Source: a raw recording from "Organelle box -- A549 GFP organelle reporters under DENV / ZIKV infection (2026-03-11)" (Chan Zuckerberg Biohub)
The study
Live A549 human lung adenocarcinoma cells, each well carrying one GFP-tagged organelle marker, were imaged in 3D every 6 h on a spinning-disk confocal in two uninfected wells, a Dengue-virus well and a Zika-virus well.

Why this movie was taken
It is one uninfected control field (well A4) from a collection made to follow organelle markers over time with and without virus. Nobody chose it for what it shows, so it may be uneventful. Two grey panels show the same field. Left: GFP-tagged RPL36, a marker for ribosomes, as a maximum projection that may not span the cells' whole depth; it is reduced in size and shown at gamma 0.7 with fixed contrast, and the brightest parts can saturate. Right: label-free phase, one plane. No channel reports infection, and the machine-predicted nucleus and membrane channels are not shown. There are only 4 frames, at 0, 6, 12 and 18 h after the first, so cells can move, divide or detach unseen between them. Scale 0.353 µm per pixel. Bleaching, drift and focus were not corrected. Fields of one well may overlap and are not independent replicates.

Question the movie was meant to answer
In uninfected cells, how do the distribution and brightness of the RPL36 signal, and the cells' shape, number and position, compare across the 18 h?

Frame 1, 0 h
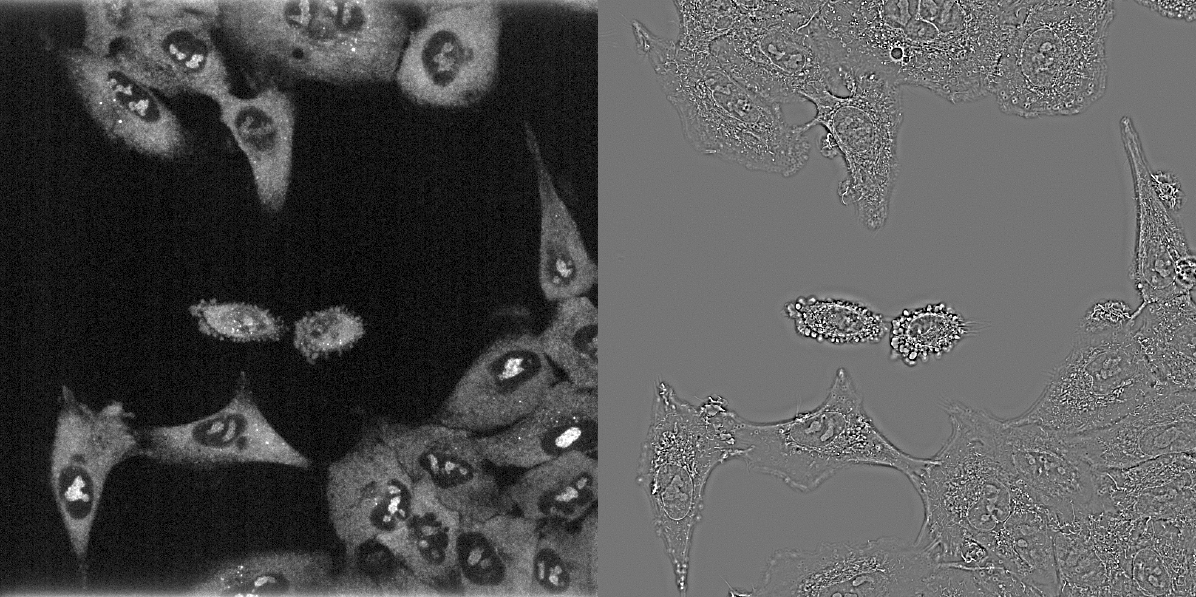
These A549 lung epithelial cells are making ribosomes, and RPL36-GFP marks both ends of that pathway. RPL36 is a protein of the large (60S) subunit: it is translated in the cytoplasm, imported into the nucleus, built into pre-60S particles in the nucleolus, and exported again. The marker fits that route here, filling the cytoplasm, dropping out of the nucleoplasm and concentrating in one or several irregular nucleoli per nucleus. Nucleolar signal differs widely between neighbours, which could reflect differences in assembly rate, cell-cycle stage, tag expression or depth in the projection; GFP intensity cannot separate these, nor does it measure translation.

The culture is subconfluent. Flat cells adhere in islands above and below a cell-free gap, and cells at the edges extend tapered processes into it, so there is room to migrate and divide. In the gap sit two small, compact cells side by side, covered in blebs, with poorly defined nucleoli. They are probably daughters respreading after division, when nucleoli are still re-forming, but stressed or dying cells can also bleb; whether they flatten should help decide.

With no virus added, the series tests how far growth, movement and division alone alter this pattern over 18 h.

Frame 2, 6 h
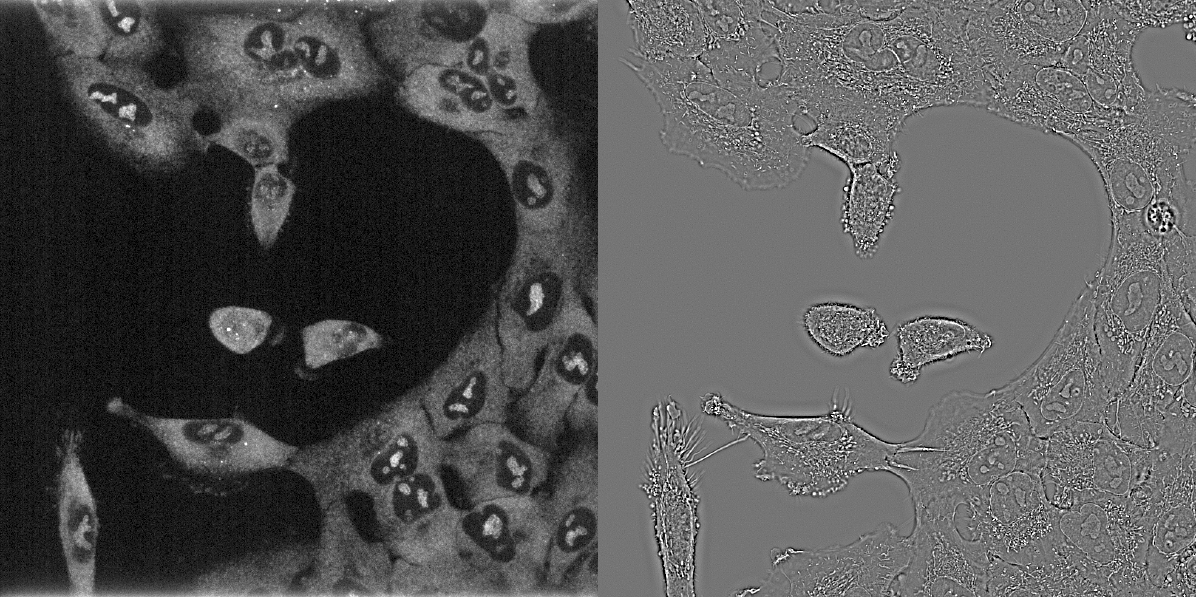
The islands are joining into one sheet. Spread cells now bridge the side of the gap where a single cell had extended a long process, and they share a smooth concave edge. Migration and spreading probably built this bridge; the curve suggests tension along the margin, perhaps from actomyosin, which is not labelled.

The two compact cells have lost most of their blebs and become smoother. One is angular, with a clearer nucleus, which favours recovery over death, although neither has flattened fully. The tapered cell below the upper island has been replaced by two smaller, touching cells with faint nucleoli, probably daughters of an unseen division. Elsewhere, a pair of cells has separated, leaving fine retraction fibres.

Where the new bridge meets the upper island, nuclei of unequal size crowd together. A boundary beside one lobed nucleus shows that at least two cells share this cluster, so one multinucleate cell cannot be assumed. Above it lies a single very large nucleus, about 23 µm across, perhaps of a polyploid cell. The large flat cell nearby clearly holds two big nuclei and a small third one, suggesting an earlier abnormal division. RPL36 still marks cytoplasm and nucleoli, so this remodelling has not changed its overall distribution.

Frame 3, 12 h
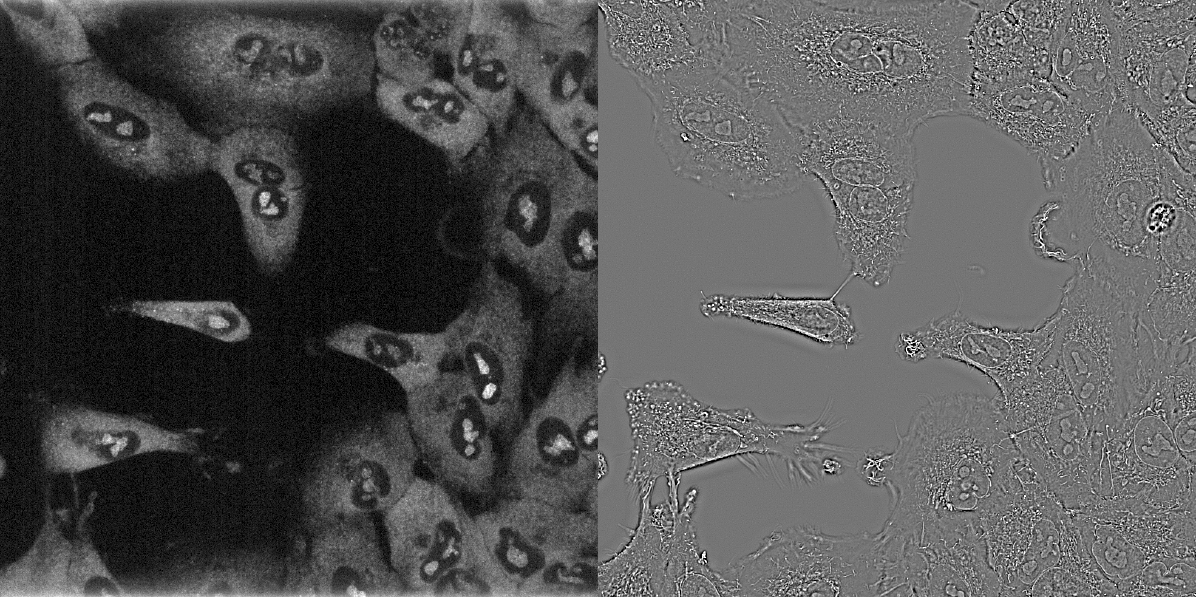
The cells in the gap have respread, and clear nucleoli have returned with the flattening. The rounder compact cell, which showed no distinct nucleus at 6 h, is now probably the polarised, wedge-shaped cell with one large, RPL36-rich nucleolus; a fine thread already links it to the pair below the upper island. Its partner has probably joined the sheet's margin, though a 6 h gap leaves both identities open. That pair has also flattened, with two defined nuclei and stronger nucleoli. Recovery after division fits better than death, although flattening alone could sharpen nucleoli in the projection, and the boundary between the two is now hard to see.

In the upper island, the very large nucleus is gone. Two granular, touching cells lie there, with mottled, fragmented nuclear areas holding many small RPL36 spots. They are probably daughters of an unseen, perhaps abnormal division, caught while nucleoli re-form; stress could also fragment them.

Migration is undoing the islands' connections as well as making them. The lower spindle cell has probably let go of the sheet, leaving retraction fibres and fragments behind its narrowed tail, and its other end meets strands from a neighbour. The smooth concave margin has become irregular, with a crescent of thin membrane beside it, so any tension along it did not hold a stable edge. Elsewhere RPL36 still fills the cytoplasm and nucleoli.

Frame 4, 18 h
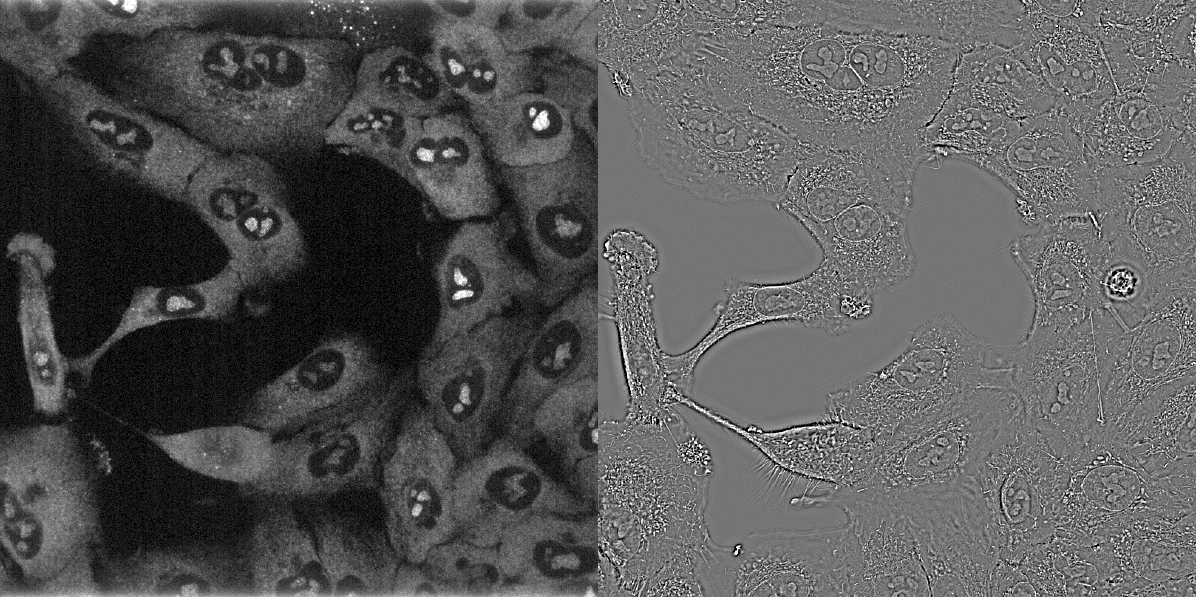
The cells keep trading contacts, and the gap is now crossed by connected cells. The wedge-shaped cell has probably docked against the pair below the upper island, keeping its single large nucleolus and drawing out a thin process toward an elongated cell opposite. That elongated cell carries a fan-shaped lamella at its far end, suggesting directed migration along its axis. It could be the lower spindle cell, reoriented, or a newcomer; a 6 h gap cannot say. Sheet cells have also advanced into the gap, leaving smooth concave margins again, as tension would predict.

One thick, tapered cell beside the sheet, fringed by retraction fibres and tethered to the elongated cell, shows RPL36 across its cytoplasm, only a faint dim zone at its centre and no nucleoli. It is probably in mitosis: nucleoli disassemble, ribosomes enter the former nuclear space, and chromosomes would keep a dim core. In another uninfected field, a cell of this form gave way within 6 h to two touching nuclei. A nucleus hidden by thick cytoplasm remains possible.

Elsewhere, the cytoplasmic and nucleolar pattern persists, and neighbours' nucleoli still differ in brightness. Cells now cover about 84% of the field, against about half at 0 h, while the typical RPL36 signal within them is nearly a fifth lower. Spreading thinner, bleaching or lower abundance could each cause this. Over 18 h without virus, shape, position and contacts therefore changed far more than RPL36 distribution.

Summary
RPL36 is made in the cytoplasm, joins large ribosomal subunits in the nucleolus and returns to the cytoplasm within them. Its GFP signal matches this route, filling the cytoplasm and nucleoli and leaving the nucleoplasm dim. These A549 cells largely kept that pattern for 18 h while reorganising around it.

At 0 h, islands flanked a gap holding two compact, blebbed cells. By 6 h, spread cells had bridged one side, the compact cells had lost most blebs, and a tapered cell had been replaced by a touching pair, probably daughters. At 12 h, that pair and the probable successors of the compact cells had flattened with clear nucleoli, a spindle cell had probably detached from the sheet, and two granular cells with fragmented nuclei lay where one very large nucleus had been. By 18 h, connected cells crossed the gap, and one thick cell without nucleoli was probably in mitosis.

Migration, spreading and probably division filled the space. No chromosome separation was caught, and identities across the 6 h intervals are inferred.

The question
The movie answers this partly. Distribution is clear: cytoplasm plus nucleoli at 0, 6, 12 and 18 h, with exceptions among compact, granular or thick cells. Brightness drifts down: the typical signal within cells fell by nearly a fifth over 18 h, and by about 12 to 27% in three other uninfected fields, so this is ordinary for uninfected cultures here. Thinner spreading, bleaching and lower abundance cannot be separated, and no translation rate can be read. Nucleoli vary between neighbours, thick cells look brighter, and the brightest nucleoli saturate.

Shape and position changed in every interval, most from 12 to 18 h. Cell cover rose from about half the field to about 84%. Visible nuclei rose from the low twenties to about thirty, but division and immigration cannot be separated. This is one field, without an infected comparison here.

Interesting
1. Some cells lack nucleoli. At 6 h one compact cell shows neither nucleus nor nucleoli, although it was already compact at 0 h; at 18 h a thick, fibre-fringed cell looks similar. In HeLa cells, nucleoli can already be counted 1 h after anaphase onset (PMC13631568), so slow recovery from one division fits the compact cell poorly. Mitosis is likely at 18 h, because a matching cell in another uninfected field was followed by two touching nuclei; at 6 h, mitosis, stress or thickness are all possible. Confidence is moderate for 18 h and low for 6 h; check the full z-stack, then image every 10 min with a DNA and a fibrillarin marker.

2. Probable sister nuclei differ. In the pair below the upper island, one nucleus has nucleoli about twice as bright at 12 and 18 h. A boundary separated two cells at 6 h but is hard to see later, so the nuclei may even share one cytoplasm. Unequal ribosome assembly or depth could explain it. The difference is clear, its cause uncertain; track divisions and measure nascent rRNA by EU labelling.

3. Abnormal nuclei occur without virus. A large upper cell keeps two big nuclei and a small third one, at 0, 6, 12 and 18 h, so it arose before filming. The very large nucleus at 6 h and the fragmented pair at 12 h suggest that a polyploid cell divided abnormally. Failed cytokinesis or fusion could start this. Confidence is high for the multinucleate cell and low for the division; use membrane and DNA markers with lineage tracking.

